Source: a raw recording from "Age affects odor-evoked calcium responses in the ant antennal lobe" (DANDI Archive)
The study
The authors image odour-evoked calcium signals in the antennal lobe of living clonal raider ants (Ooceraea biroi). They ask whether odour coding differs between young, nurse-like ants (about two weeks old) and older, forager-like ants (about two months old), using five general odorants, two alarm pheromones and the paraffin oil solvent.

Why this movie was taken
It is one of many trials in the collection, not chosen for what it shows. A 60-day-old worker receives 48% 3-hexanone, a general odorant, triggered from 2.4 to 7.4 s. GCaMP6s, in Orco-positive olfactory sensory neurons, reports calcium in their axons in the glomeruli. Two-photon imaging of the right antennal lobe; up is lateral, right is anterior (the picture may be rotated or mirrored). Top row: mean of 4 planes 25-70 µm deep; bottom row: mean of 4 planes 85-130 µm deep. Left: fluorescence; right: dF/F against the first 3 volumes (dark grey no change, brighter a rise, darker a fall). 40 volumes, 1.21 s apart, 0-47.18 s; pixels 0.385 µm. Only 8 of 33 planes are used, so glomeruli elsewhere are missed. Planes are aligned in x and y only: depth shifts can cause flicker or mottling, and bleaching slow dimming.

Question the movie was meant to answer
Does calcium in the antennal lobe change around the odour presentation, and if so where, when and for how long?

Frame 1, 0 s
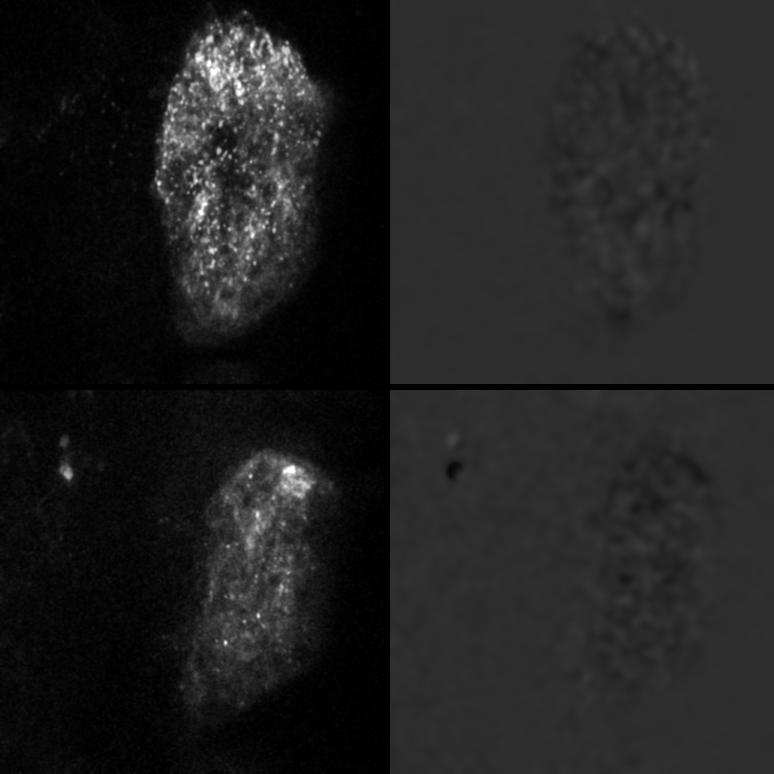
The antennal lobe is at rest before the odour. Orco-positive olfactory sensory neurons in the antenna send their axons here, where axons of neurons sharing a receptor are thought to converge on the same glomerulus, as in other insects. Clonal raider ants have roughly 500 glomeruli, so one lobe holds a very fine odour map. When an odorant opens the receptor-Orco channels, the neurons depolarise and fire, and calcium enters their terminals through voltage-gated channels to trigger transmitter release. GCaMP6s brightens as it binds that calcium, so it reports input to the lobe, not the projection neurons' output. The 3-hexanone, due at 2.4 s, tests which glomeruli receive input and for how long.

GCaMP6s already fills both depth ranges at baseline. The superficial planes are packed with bright puncta, probably axon profiles and varicosities, and densest toward the lateral end; the deeper planes are dimmer, with one strong patch near the lateral-anterior edge. That patch could reflect dense axons, high expression or resting calcium, since brightness alone does not mean activity. The dF/F shows only fine mottling and no glomerulus-sized rise; the light-dark pair outside the deep lobe suggests a small tissue shift, not signalling.

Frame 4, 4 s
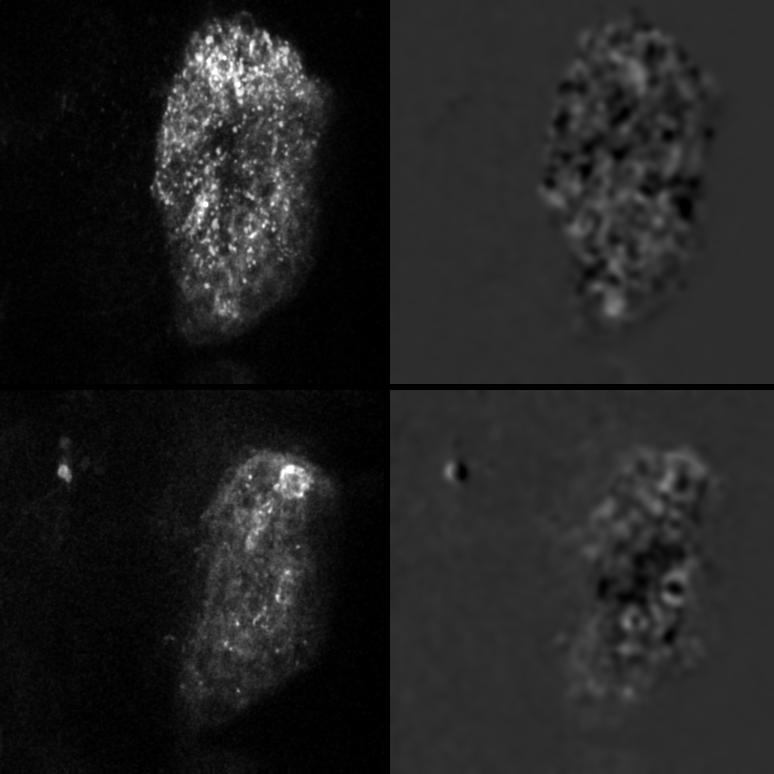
The sensory axons show no clear odour response yet, about 1.2 s after the trigger, although the tissue itself has moved. GCaMP6s normally brightens within a few hundred milliseconds, so strongly driven axons could already show a rise, unless the odour was still travelling to the antenna. Instead, small rises and falls sit side by side across both depths, and the cell or fragment outside the deep lobe again gives a light-dark pair. That pattern fits the ant's brain shifting, partly in depth, perhaps from a muscle contraction or a reaction to the odour. This is also the first volume outside the baseline average, so movement stands out more.

In the deep planes, the strong lateral-anterior patch now resolves into a ring with a darker centre. It is probably a glomerulus cut at a different level, with axon terminals packed around its rim, as in honeybees. The best candidate for real input is a compact rise at the medial tip of the superficial lobe, but it was faintly brighter before odour could act, so it needs to persist.

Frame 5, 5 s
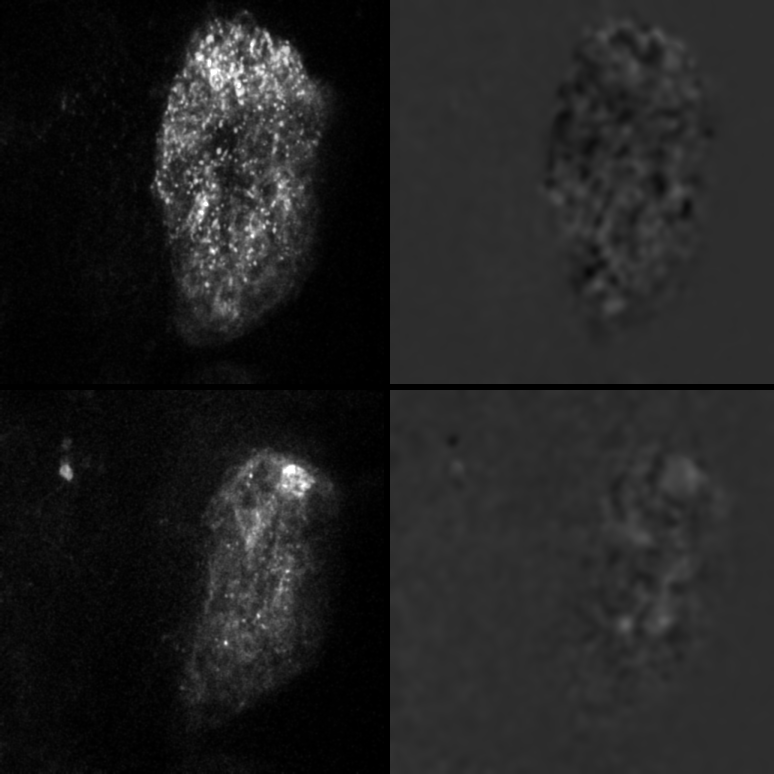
The brain has largely settled back after its movement, and the sensory axons now show the first faint hints of odour input, about 2.4 s after the trigger. Most of the light-dark mottling in the deep planes has faded, the pair at the cell or fragment outside the lobe has nearly gone, and the lateral-anterior ring has filled in to a solid patch again. So quick a reversal supports a brief depth shift, not signalling.

With the movement reduced, that probable glomerulus shows a weak, smooth GCaMP6s rise across its whole area, without a matching dark edge. Calcium entering many terminals of one receptor type would look like this, though a small remaining depth offset could too. Two smaller rises farther medially in the deep lobe are equally tentative. The superficial medial-tip candidate has weakened while odour should still be flowing, so it now looks more like movement than sustained input. No strong response has appeared.

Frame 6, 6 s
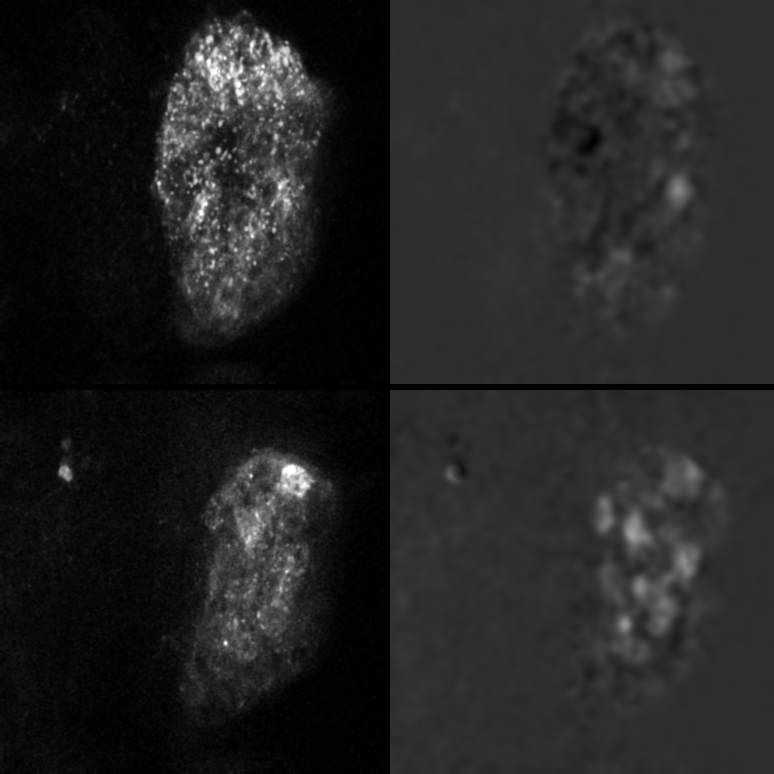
The sensory axons are now clearly responding to 3-hexanone, about 3.6 s after the trigger with odour still due to be flowing. In the deep lobe, GCaMP6s rises in roughly half a dozen or more compact, glomerulus-sized patches: the lateral-anterior glomerulus, one at the posterior edge, one between them, one along the anterior side and a cluster farther medially. Some now stand out as rounded units in the fluorescence itself. Calcium is probably entering terminals of several receptor types, since a concentrated general odorant can activate many receptors to different degrees. The weak deep rises at 5 s now look like the start of this input.

The superficial lobe responds more sparsely, with one distinct patch near the anterior edge and fainter rises laterally and medially. A small posterior dip could be reduced firing or a bright varicosity leaving the plane. The cell outside the lobe again shows a light-dark pair, so some movement remains, but it would not readily produce so many smooth rises without matching dark edges.

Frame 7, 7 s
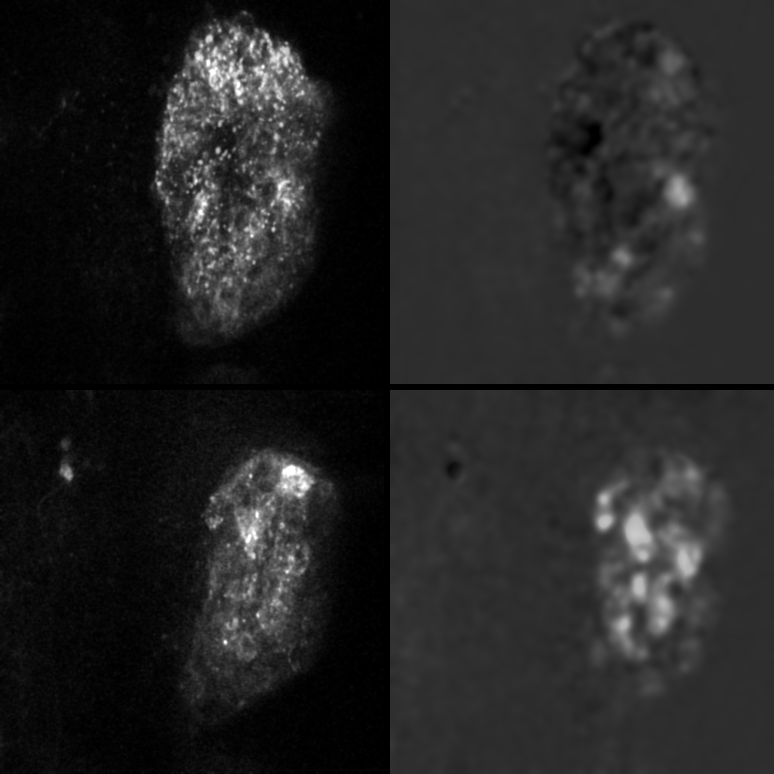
The sensory axons are driving the lobe harder as the 3-hexanone pulse nears its end, about 4.8 s after the trigger. GCaMP6s rises further in mostly the same deep glomerulus-sized patches, most strongly in the one between the posterior edge and the lateral-anterior glomerulus, and in the anterior-side patch. This repeatable map suggests that particular receptor types are still firing, with calcium entering their terminals faster than it is cleared; slow indicator kinetics probably add to the build-up. The posterior-edge response now splits into two compact spots, perhaps separate small glomeruli.

The superficial lobe stays sparse, but its anterior patch strengthens and small medial rises sharpen. The lateral-anterior glomerulus turns patchy, yet its average signal edges up to about a quarter above rest, so it is still gaining calcium, only far less than its neighbours, where the rise has about doubled in one volume. The brain is still displaced: the cell outside the lobe has dimmed and a thin process has come into view beside it. The deepening superficial posterior dip could therefore be movement or reduced firing.

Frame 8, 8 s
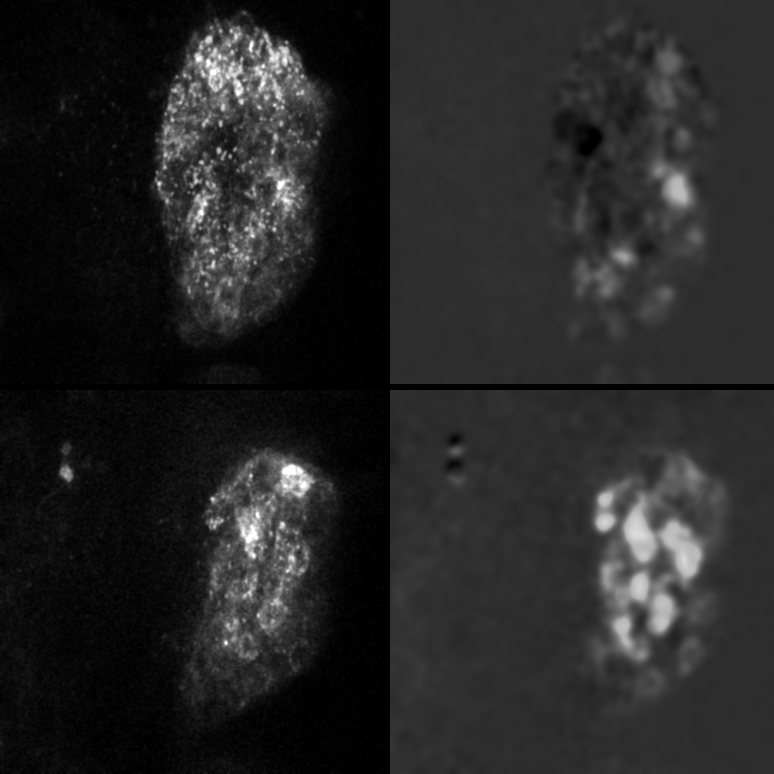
The sensory axons are still gaining calcium about 1.1 s after the pulse was scheduled to end, so input has not visibly begun to switch off. In the deep lobe, GCaMP6s brightens and fills out the same patches: the anterior-side patch has recruited the region just lateral to it, and the main medial patches reach roughly three-fifths to four-fifths of the strongest one. The response began roughly 2-3 s after the trigger, so a similar delivery delay could leave 3-hexanone at the antenna now. Continued receptor firing, residual terminal calcium and slow GCaMP6s decay could also contribute.

At the medial end, faint ring-shaped rises suggest weak input to further glomeruli, with terminals concentrated at their rims. The lateral-anterior glomerulus stays only weakly raised despite its bright baseline, so response strength is not simply following resting brightness. The superficial lobe remains sparse, led by its anterior patch. Its posterior dip persists, but the cell outside still shows paired light-dark displacement, so inhibition cannot be inferred.

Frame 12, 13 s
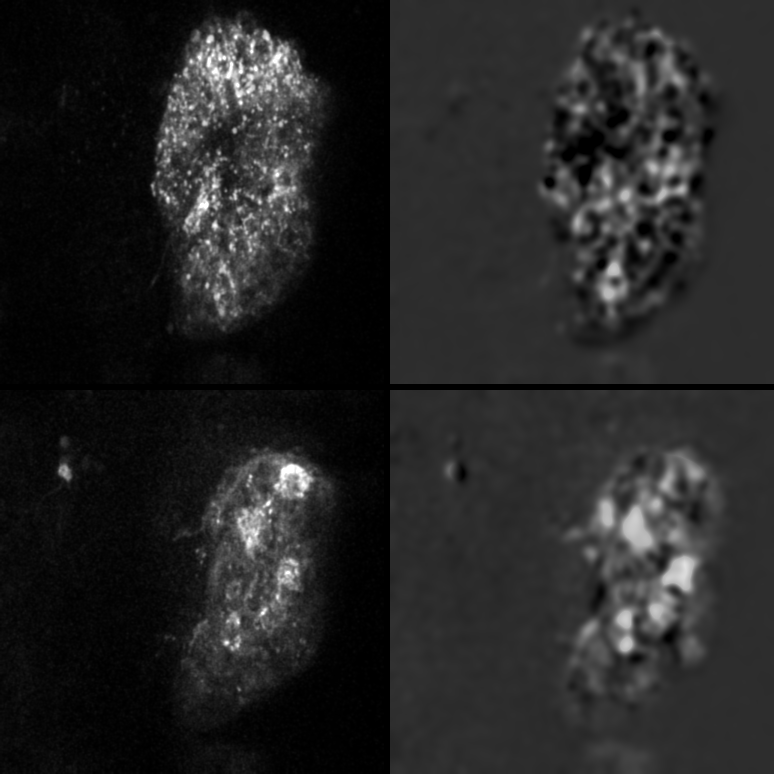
The sensory axons' response peaks only after the pulse, and then the brain moves sharply. Calcium in the deep glomeruli climbs until about 10 s, 2-3 s after the scheduled odour end, when the strongest patch glows at about two and a half times its resting level. By 12 s most deep patches have eased by about a tenth, while the superficial anterior patch, which tops out near 11 s, has scarcely fallen. Slow GCaMP6s decay alone would probably have dimmed them more by then, so the receptors are probably still being driven, perhaps by 3-hexanone lingering at the antenna, or the neurons keep firing after it clears.

The cell outside the lobe briefly realigned around 10-11 s while this map held, which supports real calcium. The superficial posterior dip held too, so reduced firing there is more plausible than I allowed, though local displacement remains possible.

At 13 s rises and falls crowd the whole superficial lobe, the lateral-anterior glomerulus shows its ring again, as at 4 s, and fine processes appear beside the posterior edge. A depth shift, probably from muscle contraction, fits best. Several deep rises survive, but their apparent shrinkage cannot be read as switch-off.

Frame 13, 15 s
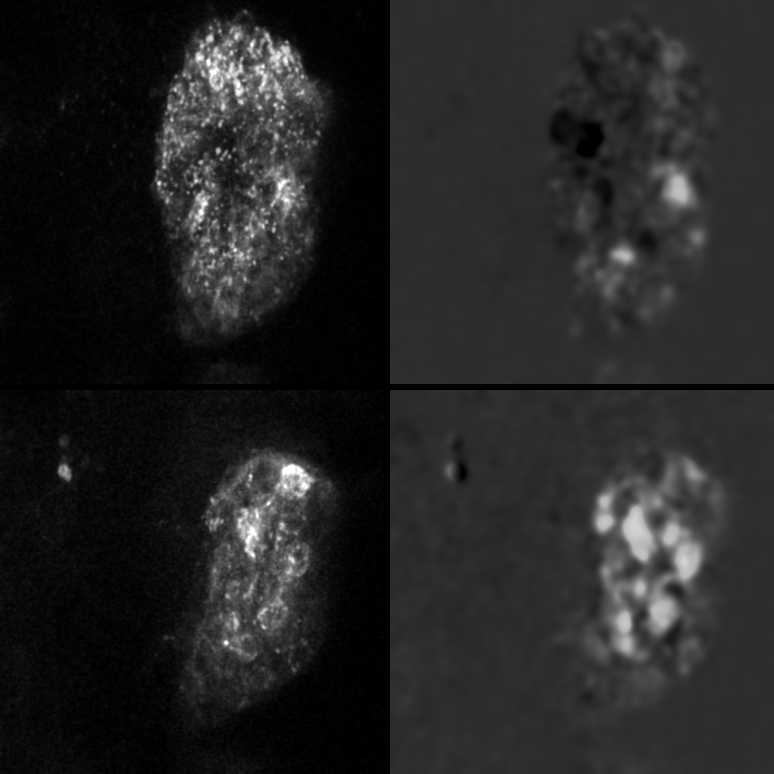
The brain has settled back after its jolt, and the sensory axons are still responding about 7 s after the scheduled odour end, though they are past their peak. In the deep lobe the same glomerulus-sized GCaMP6s rises reappear, broad and strong: the posterior-edge pair, the patch between it and the lateral-anterior glomerulus, the anterior-side patches and the medial group. Much of their shrinkage at 13 s was therefore movement, but the strongest patches have come back about a fifth to a quarter below their level at 10 s, so clearance has probably begun. Lingering 3-hexanone or continued firing after it leaves remains the likely cause of so slow a fall.

In the superficial lobe the mottling collapses to a strong anterior patch, a smaller medial rise and the posterior dip. That dip forms two compact, adjacent dark patches with no matching bright edge, which could mean lowered terminal calcium. 3-hexanone might silence spontaneously active receptors, as some odours do in flies (PMC5676773), or GABAergic local interneurons might inhibit the terminals (PMC4994068). However, this spot was already about a tenth dimmer by 2-5 s, before the odour response was established, and the cell outside still shows a light-dark pair, so a lasting depth offset is not excluded.

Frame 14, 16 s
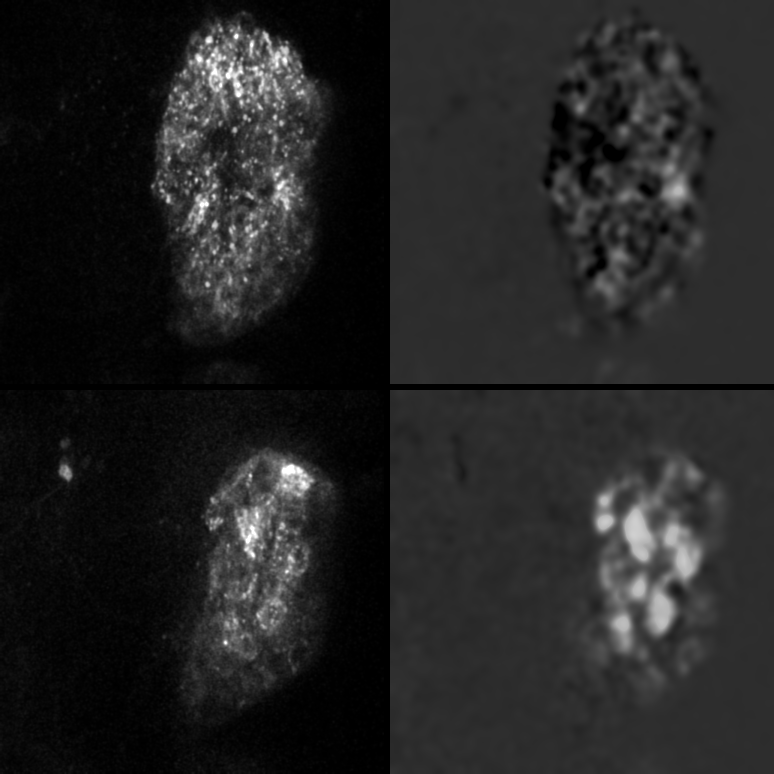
The brain has moved again, this time mainly disturbing the superficial lobe, while the deep sensory axons keep responding about 8.5 s after the scheduled odour end. Fine rises and falls again fill the superficial planes, as at 13 s. The cell outside the deep lobe now shows only a faint dark streak, so the whole brain did not shift equally. Planes are scanned in sequence, so a brief jolt could have hit mainly the superficial ones, or the tissue may have tilted or sheared.

In the deep lobe, GCaMP6s still marks the posterior-edge pair, the strong patch beside it, the anterior-side patches and the medial group. Their persistence with better alignment strengthens the case for continuing calcium entry. The same alignment also shows the decline more plainly: the deep texture closely matches that at the 10-11 s peak, yet the main patches stand about a fifth to a third lower. Calcium is therefore probably leaving these terminals faster than it enters, in the strong inputs as well as the faint rises between them.

The superficial anterior patch survives, dimmer, while the medial rise and posterior dip break up into the mottling, so neither can be judged here.

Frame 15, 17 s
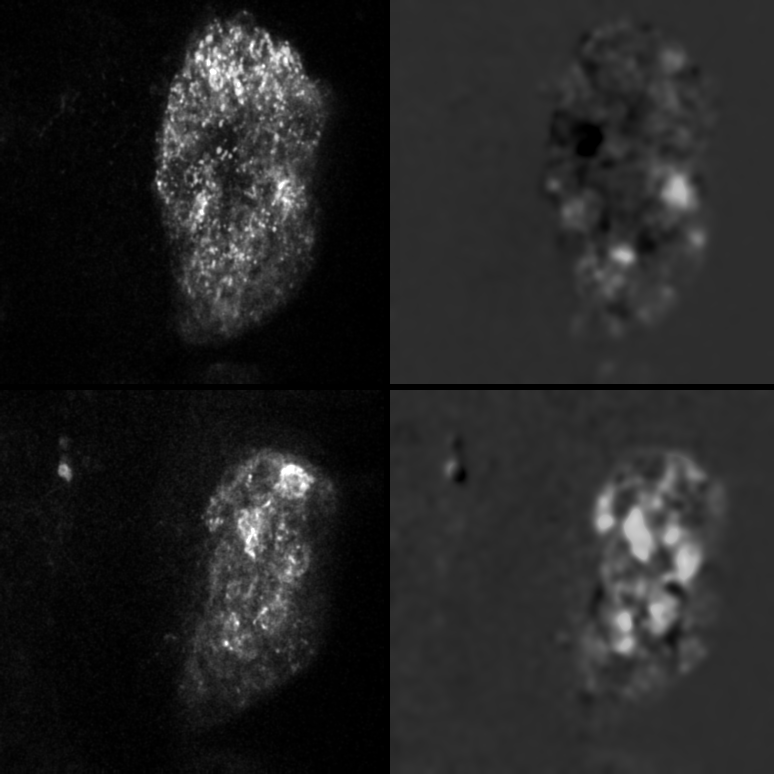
The superficial axons settle back into their odour map after the jolt, showing that calcium input there also continues, about 9.5 s after the scheduled odour end. The mottling collapses within one volume, and GCaMP6s again marks a strong anterior patch and a compact medial rise, with weaker spots along both margins. Calcium in these terminals was therefore probably raised throughout the jolt, which only masked it.

One of the weaker spots, near the posterior margin, is new: its terminals were at rest through the whole pulse and until 16 s, and now stand about a quarter above it. This could be late input to another glomerulus, or tissue that settled at a slightly different depth after the jolt.

The posterior dip also returns, now as one compact dark patch. Its reappearance where it was before would fit a local fall in terminal calcium, through less spontaneous firing or presynaptic inhibition, though a bright varicosity repeatedly leaving the plane could look similar.

In the deep lobe, the posterior-edge pair, the strong patch beside it and the anterior-side patch hold. The medial group weakens and breaks up, but dark edges now flank it, the lateral-anterior glomerulus shows its ring and the outside cell's light-dark pair is back. Deep displacement probably explains much of that loss, so switch-off is not established.

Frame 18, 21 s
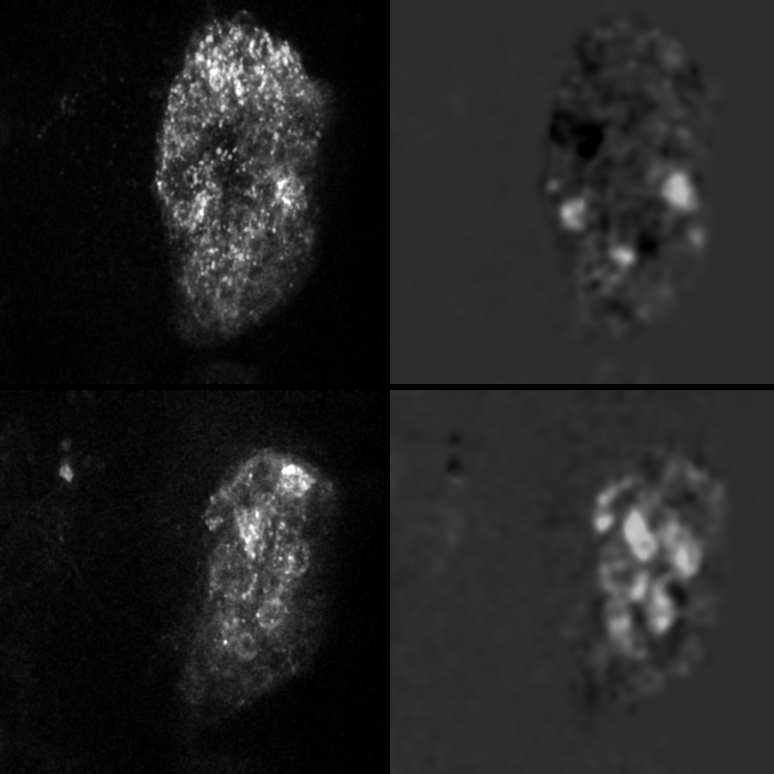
The sensory axons are losing calcium slowly, but their odour map is still plain about 13 s after the scheduled odour end, so this input far outlasts the pulse. In the deep lobe, GCaMP6s still marks the posterior-edge pair, the strong patch beside it and the anterior-side patch. All three now stand roughly 40% below their peak at about 10 s, and since 17 s the anterior-side patch and posterior-edge pair have fallen most. Entry is probably dropping behind clearance as 3-hexanone thins out or the receptors adapt; with so slow a fall, some receptor drive or firing probably continues.

The medial deep group switches between two layouts from volume to volume, with a central spot strengthening, weakening and returning. Terminals of a given receptor type would not be expected to trade calcium this way, so small depth shifts probably bring different parts of the glomeruli into view; two ringed glomeruli now show there in the fluorescence.

In the superficial lobe, the anterior and medial rises hold, while the patch near the posterior margin strengthens over several volumes to more than double its level at 17 s. This could be slow recruitment of another glomerulus, but the nearby dip has also spread toward that margin, so local displacement remains possible.

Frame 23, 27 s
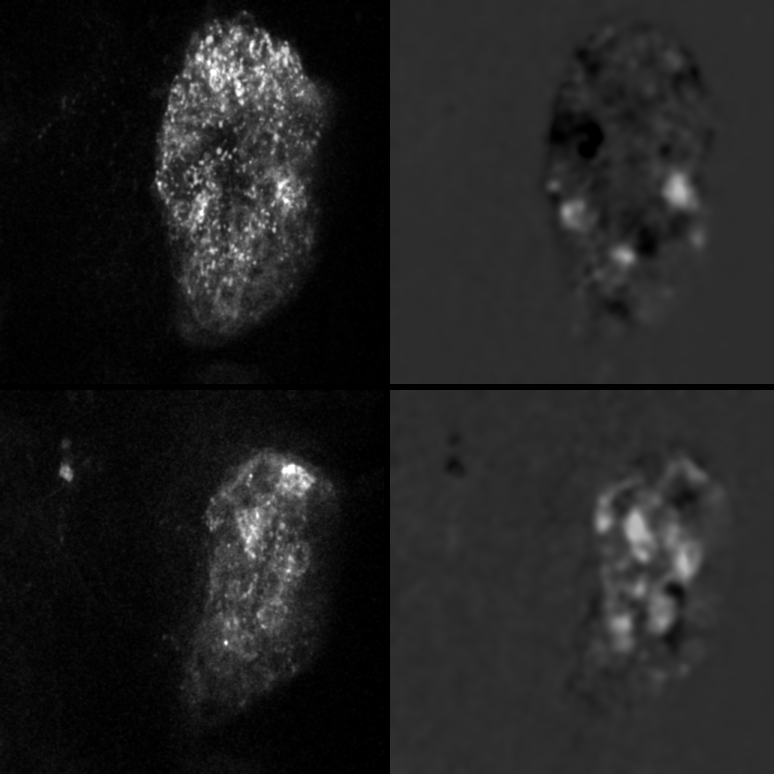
The sensory axons go on losing calcium, slowly and unevenly, about 19 s after the scheduled odour end. In the deep lobe, GCaMP6s fades gradually in the medial group, its central spot most clearly, in the posterior-edge pair and in the strong patch beside it, which narrows but stays the brightest. Most of the main deep patches have now fallen to about half their peak or less, while the anterior-side patch changes little over these few seconds. Receptor drive is probably falling as 3-hexanone clears or the receptors adapt, letting pumps and exchangers remove calcium faster than it enters. Bleaching alone should not leave some glomeruli nearly unchanged. The outside cell is similarly displaced at the start and end of this interval, which favours real clearance, although the lateral-anterior glomerulus's darker centre shows that local depth still varies.

In the superficial lobe, the anterior patch barely declines, while the posterior-margin rise that had been strengthening now weakens. A brief disturbance near the medial end at 24 s passes. The adjacent dip persists, so any inhibition there has not visibly lifted.

